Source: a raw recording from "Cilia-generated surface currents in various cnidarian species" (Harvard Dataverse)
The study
Live cnidarians of many groups (corals, anemones, octocorals, jellyfish and others) were filmed with fluorescent beads to trace any water movement along the body surface, usually three specimens or colonies per species. No treatments or controls are recorded.

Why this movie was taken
It is one of three colonies filmed for this gorgonian octocoral (branches with retractile eight-tentacled polyps). A concentrated suspension of 63-75 µm fluorescent beads was applied; when is not recorded. Magnified colour video under red fluorescence lighting, single view. Beads are bright dots, clumps or clouds, and discs when out of focus; glow enlarges them. Cilia are not labelled and no tissue stain is recorded; tissue and background tints depend on lighting. Orientation and scale are unknown; the round black border is the edge of the optics. 300 frames, 0.1668 s apart, cover 24.0 to 73.9 s of a 225 s video: an excerpt chosen for a steady view, one frame in 5 kept, dark margins cropped, contrast unchanged. Beads can also move by sinking, leftover flow or the animal's own movements, and can stick in mucus; whole-view shifts and focus or brightness changes may come from the camera or operator.

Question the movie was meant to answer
Do beads on or near the colony move, and if so where, in which direction and how fast, and is any movement consistent with a current along the surface?

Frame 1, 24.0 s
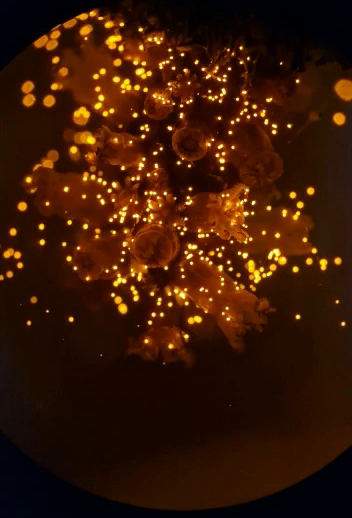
This is a branch of a gorgonian, a colony of polyps joined by shared tissue, the coenenchyme, and by canals that carry fluid between them. In octocorals generally, each polyp has a hollow, water-inflated column, eight pinnate tentacles around a mouth, and a pharynx whose ciliated groove, the siphonoglyph, drives water inward to keep the column inflated. Muscles can fold the tentacles and pull the polyp down. Food mostly arrives on ambient flow and is caught passively by the tentacles (PMC10038146). Whether cilia on the outer epidermis also move water or mucus along the surface is what the beads are meant to test; such beads may also sink.

Most polyps are extended but not fully open. Several translucent columns project outward in side view, so they are probably still inflated, yet most of their tentacles form short, crumpled crowns; the crown carrying most beads still holds one fringed tentacle out, and one out-of-focus polyp spreads its tentacles. Others face us as rounded ends with radial folds, probably tentacles drawn in over the mouth, perhaps a response to handling or to the bead dose. Beads lie over columns and crowns and crowd between polyps, at many depths judging by their focus. Some may be held in mucus or on tentacles, others suspended; a single frame cannot separate these or show a current.

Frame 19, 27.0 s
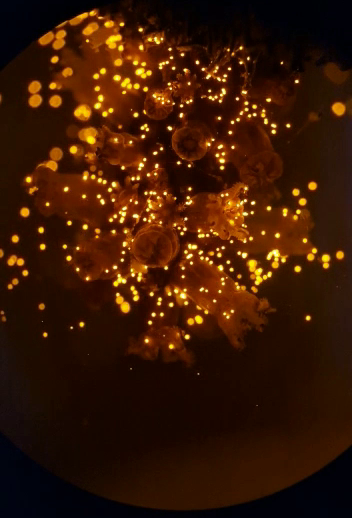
The water around the colony is moving, and at least one bead beside a polyp moves too. Columns stay extended and crowns stay crumpled; in the loaded crown one lower tentacle seems to twist slightly near 26.7 s, without folding in. Most beads over columns and between polyps keep their places, probably held by mucus or tentacles or lying in sheltered water. On the slanting column low on the downstream side, however, one bead as sharp as the seated beads around it glides toward the crown, about two apparent bead widths in 3 s, and a second creeps the same way. Ciliary transport along the column or slow water passing over it could both do this.

Beads beyond the polyps drift steadily, in directions that change around the colony: inward and downward in view along one flank, across beneath the lowest polyps, then upward past the opposite flank. Particles in the open water below travel fastest, several times farther than beads beside the columns. Different directions argue against sinking alone. Speed that rises away from the tissue suggests leftover circulation in the dish, slowed and deflected by the colony, though depth differences complicate that comparison.

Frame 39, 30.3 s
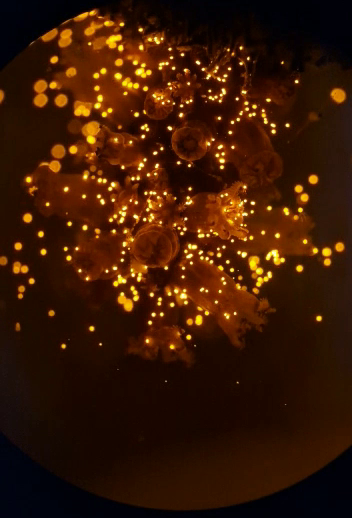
The polyps remain quiet while water keeps flowing past them. Columns hold their length, and I see no tentacle stroke or infolding, so polyp movement is not driving the flow. Most beads on the columns and in the loaded crown stay put, consistent with being stuck to mucus or tentacles. The exception is on the slanting column: the sharp bead there keeps gliding toward the crown, about one bead width in this interval and slower than before, while its companion comes to rest on the column. Its path runs across the column's axis and nearer the direction of the stream passing below, so passive carriage in slow water close to the polyp is at least as likely as transport by epidermal cilia.

On the flank where water arrives, beads above the outstretched polyp drift inward, level or slightly upward, while those below it move inward and downward. This split fits outside flow dividing around the colony as an obstacle. The stream still runs beneath the lowest polyps, then beads rise past the opposite flank, against what sinking would do if downward in view is truly down.

The fastest particles, crossing most of a polyp's width here, are tiny specks, perhaps not beads, and may lie at another depth.

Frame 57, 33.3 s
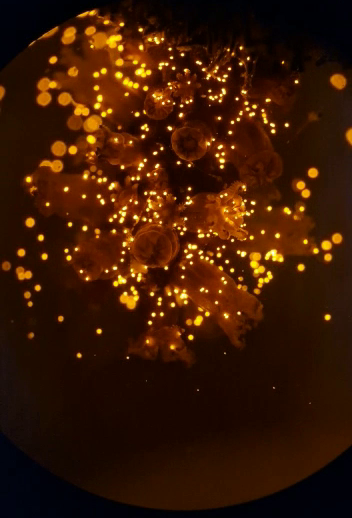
One polyp breaks the colony's quiet. On the slanting column low on the downstream side, a fringed tentacle that reached past the crown until almost the end of the interval swings inward against the crown between about 32.8 and 33.3 s. So fast a movement points to its muscles folding or curling it. The sharp bead gliding over the same column is still short of that tentacle, and no other touching bead is evident, so I cannot name a trigger. That bead advances by a little over one bead width toward the crown; the beads seated around it, and those on the other columns and crowns, stay put.

Drift beneath the colony continued before this, so the tentacle did not drive it. Here clear beads, not just specks, show the gradient: the outlying ones approaching the lowest polyp travel about twice as far as one nearer the tissue. Past the opposite flank, beads rise and some now bend inward, while another enters the view rising toward the colony. That looks like a broad, curving dish circulation, though depth still limits comparison, and the gliding bead keeps slow surface transport open.

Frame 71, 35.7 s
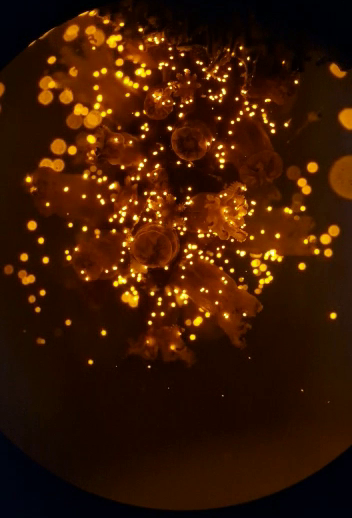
The bead gliding over the slanting column now reaches that polyp's crown. It covers nearly two bead widths, its fastest stretch so far, just after the tentacle there folded; the fold may have drawn it along, or opened its path, or the timing may be chance. In black corals, epidermal cilia drive flow up toward the mouth and then out toward the tentacles (PMC13319206), so the route fits ciliary transport, but it fits slow passing water as well.

Elsewhere the polyps hold still, so whatever folded the tentacle did not spread to neighbours. Columns stay inflated and crowns crumpled, the folded tentacle shows no clear re-extension, and beads in the loaded crown and seated on columns mostly keep their places.

Beneath the colony, beads still slide across, and on the incoming flank the outer ones outrun those nearer the polyps. One small bead or speck skims under the lowest crown, covering about half a polyp width, nearly as fast as the open-water specks. Proximity in view does not guarantee slow flow: it may lie at another depth.

Past the opposite flank beads keep rising, and a strongly defocused one enters moving quickly inward. Flow at several depths and in opposing directions favours dish-wide circulation outside the colony.

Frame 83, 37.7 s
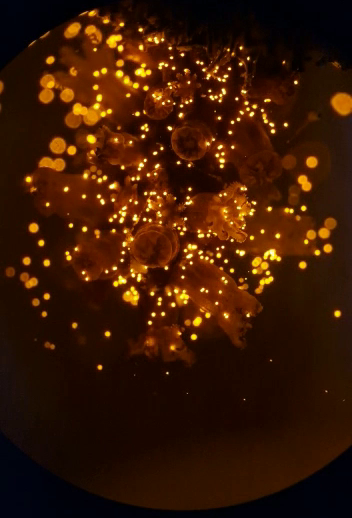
The loaded crown begins to handle its own surface: at about 37.5 s a tentacle that had lain turned back over the column starts to flip inward over the crown, probably by local muscle, since the column does not shorten. Other polyps keep their posture, and the slanting polyp's folded tentacle has not visibly re-extended. The bead that glided over that column slows against the crown and now lights the tissue beside it, so the tentacles have probably caught it. The small bead or speck skimming the lowest crown, by contrast, passes on uncaught, perhaps at a different depth.

Beneath the colony, an outer bead drifts more than twice as far as one closer to the lowest polyp. Past the opposite flank, beads beyond the polyps keep rising, the outer ones faster and some bending inward. The strongly defocused bead sweeps inward toward a polyp, then fades while still moving. Its disc stays about the same size, so it probably left the light rather than being captured. All this still favours outside circulation slowed near the colony; ciliary transport beside the polyps is neither shown nor excluded.

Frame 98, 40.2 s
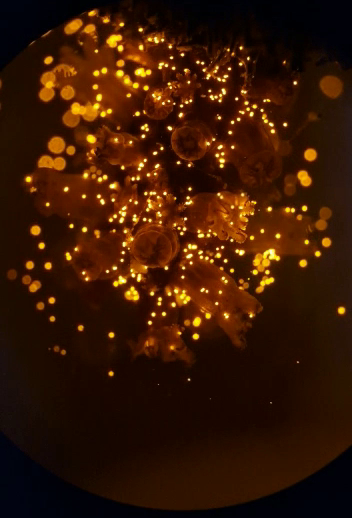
The loaded polyp folds two tentacles inward in turn, and the second carries a bead toward the mouth region. The tentacle that began to flip off the column completes its fold over the crown by about 38.5 s. Then, from about 39.7 s, the uppermost fringed tentacle bends inward within about half a second, and a bead near its tip travels with it, several bead widths toward the crown's centre. In octocorals generally, a caught particle is delivered this way, so this is feeding-type handling, though beads are not food and the response could also be cleaning or irritation. The column keeps its length and the neighbours stay still, so the muscle action is local.

On the downstream flank, a drifting bead looks caught but probably is not. Tentacle side branches (pinnules) cut dark stripes across its defocused disc as it moves inward, then it dims, so it is passing behind that polyp's tentacles. Another bead rises and fades beside a column whose edge then glows, probably backlit by it.

Some beads that look close to tissue therefore lie well behind it. Beneath the colony, outer beads still outrun inner ones, consistent with outside circulation.

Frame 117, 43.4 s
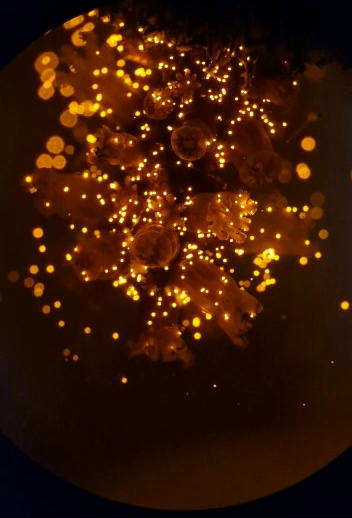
The loaded crown finishes its fold and leaves a bead near the centre of the crown. By about 40.5 s the tentacle has brought the bead to the meeting point of the folded tentacles, near where the mouth should lie, and it rests there to the end of the interval. That completes a feeding-type delivery; I see no swallowing yet. The column keeps its length, and the action does not spread to neighbouring polyps.

Meanwhile the water's path around the colony becomes easier to see. On the upper incoming flank, a defocused bead striped by a polyp's pinnules appears to slide out from behind them and away from the colony, so that tentacle did not hold it. Lower on the same flank, beads still move inward and downward, those beneath the colony slide across, and those on the far flank rise and bend inward. Together these directions suggest one loop around the colony, though depths differ. The outer bead below moves more than three times as far as one near the lowest polyp. This favours dish circulation; slow ciliary transport remains untested by held beads.

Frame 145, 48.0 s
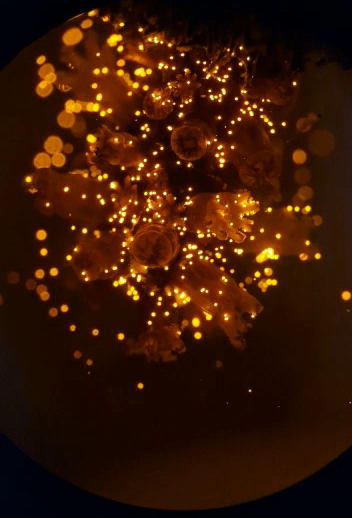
The lowest polyp now draws in part of its crown: between about 45.7 and 46.5 s its downstream tentacle shortens or curls toward the mouth, and it stays drawn in. A bead over that crown, already dimming, disappears under the curl. The other columns hold their posture, so this is probably local tentacle muscle action. A dim, defocused bead appears just beyond the former tentacle tip and moves off downstream. The fold may have uncovered it or contact may have triggered the fold, but it was evidently not captured.

In the loaded crown, the bead delivered to the centre stays bright until about 46 s, then slips slightly and begins to dim, as folded tissue closes beside it.

The flow neither stops nor reverses with these movements. The outer bead beneath the colony covers about three times the distance of one near the lowest polyp, while beads on the far flank rise and a very defocused one enters inward and upward. Low on the incoming flank the inward, downward drift is slowing. Higher on that flank, the bead freed from the pinnules keeps drifting outward and another leaves the view. Dish circulation still fits best, though held beads cannot exclude weak ciliary transport.

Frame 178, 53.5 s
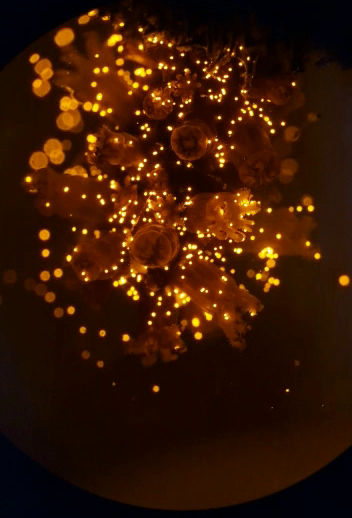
The loaded polyp's folded tissue now covers the beads at its centre. The delivered bead shrinks and is gone by about 51 s, and a second bead nearer the column vanishes by about 53 s, while a bright patch stays in the dark fold beside them. The fold deepens gradually, with no sudden curl, and the column stays extended, so tentacles or the oral tissue are probably closing slowly over the beads. That is what taking particles in could look like, but hiding under a fold would look the same, so I would not call it swallowing. The other columns hold their posture.

Outside flow continues but weakens on one side: low on the incoming flank the inward, downward drift slows almost to a stop. Beneath the colony, the outer bead still covers more than three times the distance of one near the lowest polyp, while a dim, defocused bead travels about five times as far as that outer bead. Beads at different depths thus move at very different speeds, weakening any reading from distance to tissue alone. On the far flank, beads rise and bend inward; one disc gains a dark notch, probably passing behind a pinnule or debris. Dish circulation still fits best.

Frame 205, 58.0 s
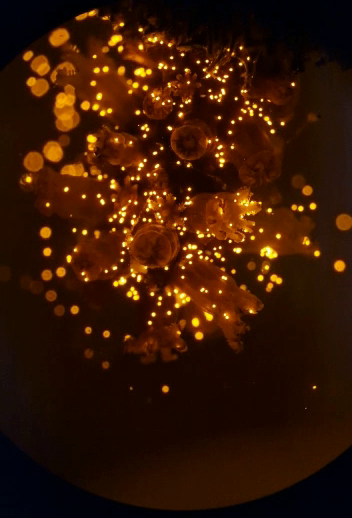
On the lower incoming flank the water turns: beads there stop sinking in view and begin to creep upward, with hardly any sideways drift, while the polyps hold their columns. A steady cilia-driven current should not turn, so changing dish circulation is the likelier driver. The loaded crown keeps its fold, and one more bead near it dims as tissue seems to cover it.

On the downstream flank, three very defocused beads beside the upper polyp drift inward and disappear behind its crown and column by 58.0 s, without any tentacle closing. They were probably hidden, not caught. Similarly, a slow bead reaching the lowest crown dims as tentacles cover it. On the upper incoming flank, another bead appears striped by pinnules and drifts outward.

This inward passage on one side and outward passage on the other suggests that the circulation also runs behind the colony, though no bead can be followed all the way through. A new bead enters the far flank moving inward and upward, while the outer bead below still travels several times as far as the one at the lowest crown. Most beads seated on tissue stay put, leaving weak ciliary flow unresolved.

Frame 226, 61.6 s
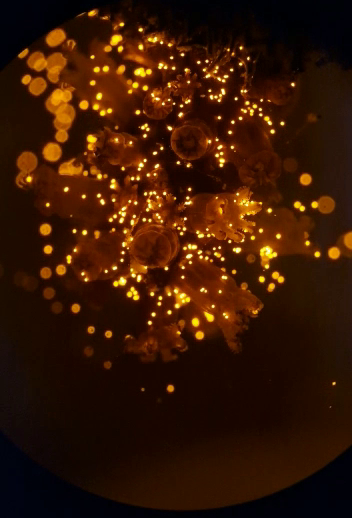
The slanting polyp shifts the bead held in its crown: the bead-lit tentacle tissue curls beneath it and moves it slightly outward, by about one bead width, while the column stays extended. Probably the tentacle itself moves, since bead and tissue go together. The loaded crown and lowest polyp hold their folds. On the upper downstream polyp, the crown keeps its shape; its column only looks narrower because the defocused beads that glowed behind its edge pass out of sight.

Nearby, a large defocused bead sweeps inward and upward faster than its smaller neighbours. Three beads beyond the loaded crown instead creep slightly outward, while beads on the polyp behind them stay fixed, so camera drift is unlikely. This opposing creep could be a slow eddy behind the crown or flow at another depth; weak ciliary flow is possible but not shown. Low on the incoming flank, the upward creep strengthens and the outermost bead now goes outward as well, so the earlier inward stream there has reversed. Higher up, a pinnule-striped bead clears the tentacles and drifts outward, still uncaught. A changing dish circulation fits this better than a steady surface current.

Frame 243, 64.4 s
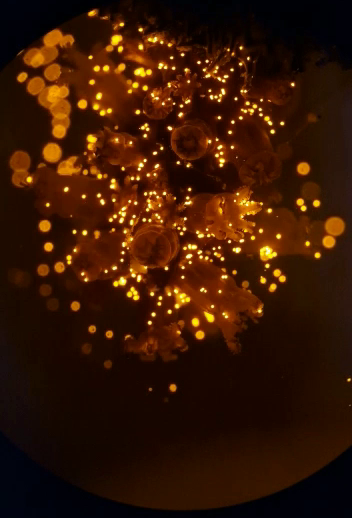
The columns stay extended while two crowns work slowly. The slanting polyp's tentacle carries its bead a further bead width or so outward, and in the loaded crown a bead comes back into view within the fold, so at least one bead there may have been hidden rather than swallowed. None of this accounts for the outside flow, which is now clearly reversed on the lower incoming flank: beads there creep outward and upward, joining the outward drift higher up. The most defocused move farthest, while sharper ones near the tissue barely shift. The simple loop around the colony I proposed no longer holds here; a weakening or wandering dish circulation is probable, since a steady cilia-driven current should not reverse.

On the downstream flank, a large defocused bead sweeps inward and upward while a very dim disc beside it fades at a rear polyp's edge, probably passing behind it. Three beads beyond the loaded crown still creep slightly outward. Below the colony, a speck and a dim bead travel more than twice as far as the bright bead beside them, again implying different depths. Most beads on tissue stay put, leaving weak ciliary transport untested.

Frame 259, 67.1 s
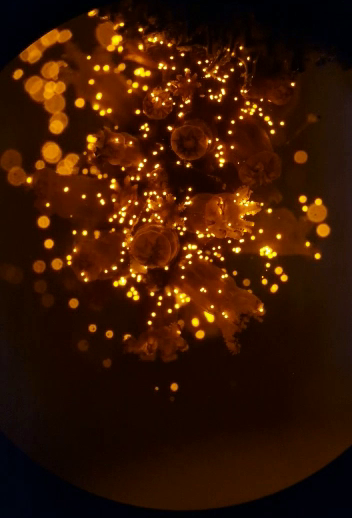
The loaded polyp draws in another tentacle: its lowest fringed one, opposite the earlier fold, shortens to a smooth lobe over about 64-67 s, while the column keeps its length. That is slower than the earlier folds and again local. In the column-side fold, beads remain visible and none is seen entering the mouth.

Water beyond the colony moves in separate layers. On the downstream flank, the largest defocused bead sweeps inward and upward until its disc overlaps one of the small sharp beads, which are creeping slightly outward and upward. Neither is visibly deflected, so the two were probably never close: the opposing motions belong to different depths and need no converging current at the surface. A bead higher up rises beside the upper polyp and dims, and the very dim disc near it fades completely, perhaps passing out of the light.

On the incoming flank, the outward and upward creep persists, so the reversal was not a brief wobble. Beneath the colony, the bright bead barely advances while a speck and a dim bead go about three times as far, again suggesting layered circulation. Most beads seated on tissue stay put, leaving weak ciliary flow unresolved.

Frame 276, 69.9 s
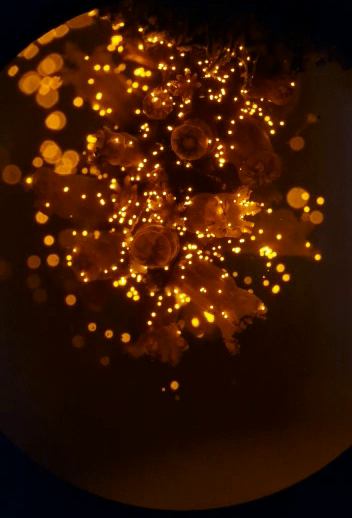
The lowest polyp rearranges its crown: from about 67.2 s one lower tentacle tucks up out of sight while its neighbour stretches down to a fringed tip, and the reshaping goes on to 69.9 s. Over some three seconds, one tentacle closing as another opens suits muscle redirecting tentacles rather than a withdrawal, while the other columns hold. A bead at the crown's upstream edge, dimmed by tentacles, emerges bright by 69.9 s almost where it was, so it had been covered, not caught. A bright bead on the polyp's other side is reduced to a crescent without moving, as the edge of an out-of-focus polyp gradually covers it; that is occlusion, not capture.

The outside flow does not follow this movement. On the incoming flank beads still creep outward and upward, and downstream the largest defocused bead passes clear of the sharp beads, which keep creeping outward, strengthening the case for separate depths. Below, the bright bead now edges upward while the speck and dim bead still slide across. Weakening, layered dish circulation remains likeliest; held beads reveal no surface current.

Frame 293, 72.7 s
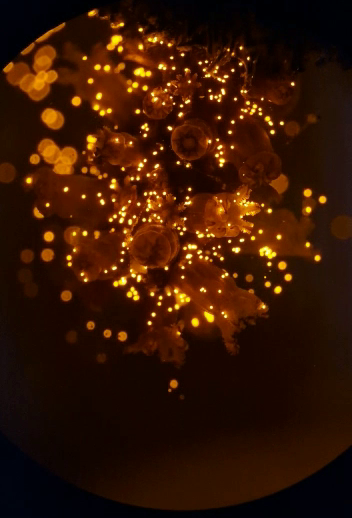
The lowest polyp keeps opening slowly: the fringed tentacle it stretched down now hangs farther out and a gap opens beside it, while its upstream tentacle lengthens again. I see no quick fold in any polyp, and columns stay inflated. The water still moves, so no muscle action explains it.

On the downstream flank the largest defocused bead sweeps inward and upward, then is partly hidden behind the upper polyp by 72.7 s. That confirms it lies deeper than the tissue and is neither captured nor riding a surface current. A smaller dim bead rises to overlap the sharp ones, which barely creep.

On the incoming flank, beads keep drifting outward and upward. One loses most of its disc behind the end of a polyp, while higher up a bead notched by pinnules becomes round again and drifts off, uncaught. Beneath the colony the bright bead nearly stalls as the speck and dim bead slide on several times farther.

All this fits layered, probably fading dish circulation. Most beads seated on tissue stay put, so no surface current is shown, though weak ciliary flow is not excluded.

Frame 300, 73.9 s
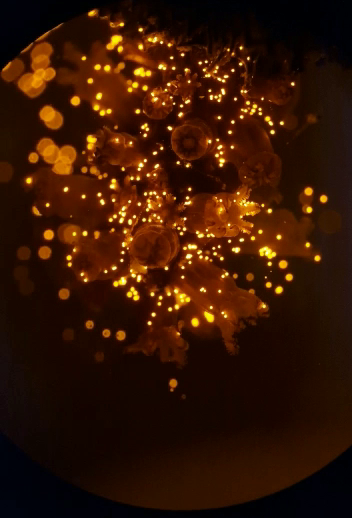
The polyps end the excerpt with columns inflated, the loaded crown still partly folded, and the lowest crown holding its fringed tentacle out, while water continues to carry beads past them. On the downstream flank the large defocused bead, half hidden at 72.7 s, disappears behind the upper polyp by about 73.6 s without any tentacle closing, so it was covered rather than caught. A very dim disc follows it inward and upward, while the nearby sharp beads creep slightly outward, again at a different depth.

On the incoming flank, beads still drift outward and upward, the dim ones farthest. Below the colony the bright bead barely rises as the speck and dim bead slide on.

Overall, the reversal on one flank and the opposing layers fit changing, probably residual dish circulation better than a steady current along the epidermis. Most beads seated on columns show no visible transport, and sticking could hide weak ciliary flow. The bead that earlier glided over the slanting column into its crown is the exception; as it moved broadly with the passing stream, it cannot decide between cilia and outside water.

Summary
This gorgonian is a colony of polyps, each a probably fluid-inflated column with tentacles worked by its own muscles. From 24.0 to 73.9 s the columns stayed extended and most crowns stayed crumpled. Three polyps made local tentacle movements: the slanting polyp near 33 s, the loaded crown near 38, 40 and 64–67 s, and the lowest polyp near 46 s and again from 67 s, when it partly reopened. None spread visibly to neighbours.

Two crowns handled beads. In the loaded crown a tentacle folded inward at 39.7–40.5 s and left a bead near the crown's centre, where it rested until about 46 s and vanished under tissue by about 51 s. On the slanting polyp a bead glided over the column, reached the crown by about 36–38 s, and later moved outward with a tentacle. No swallowing was seen. By 48.0 s the loaded crown's other fringed tentacles reach farther out than at 35.7 s, so it partly opened as well as folding.

Water movement continued independently. Beads first went inward and downward on one flank, across beneath the colony and up the other. On the lower part of the first flank the drift slowed to almost nothing by about 53 s, crept upward by 58 s and ran outward and upward by 64 s; beads higher on that flank had turned outward earlier, by about 40 s. The bright bead below nearly stalled.

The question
The movie answers partly. Free beads clearly move. In open water, some beads and specks go several times farther than beads near tissue, but in-view distances mix depths and lack a scale, so I give no absolute speeds. Occlusions at 40.2, 58.0 and 72.7–73.6 s show that some apparent contacts are passages behind polyps. Reversal and opposing layers favour residual circulation, perhaps combined with sinking.

Near the surface, most seated beads hardly moved, but one bead travelled about seven apparent bead widths over the slanting column toward its crown between 24.0 and 37.7 s, roughly half a bead width per second. In black corals, ciliary flow runs up toward the mouth and then toward the tentacles (PMC13319206), so this is consistent with surface transport. Its path also lay near the direction of the passing stream, so slow outside water is an equal or better explanation. No steady surface current is established.

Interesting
1. Polyps act one at a time. This could mean that conduction between polyps is weak or has a high threshold, so light disturbance stays local. I am fairly sure of the local movements, but not of their triggers. Touching single tentacles with graded force, with and without beads, would test it.

2. A tentacle delivered an inedible bead to the crown's centre, and beads there then disappeared under tissue; one was back in view in the fold by about 64 s. The polyp may accept, hold or reject such particles; I am sure of the delivery, not of the outcome. Side-view filming, then checking the gut cavities for beads, would separate these.

3. Free beads on the upper incoming flank become larger discs by 64.4–73.9 s while seated beads stay sharp. They are probably changing depth, by flow or sinking, so the view misses part of their motion. I am moderately sure. Two-camera tracking beside a dead branch, with small neutrally buoyant tracers, would separate sinking, leftover flow and ciliary pumping, and would show whether beads still glide over a column without live cilia.

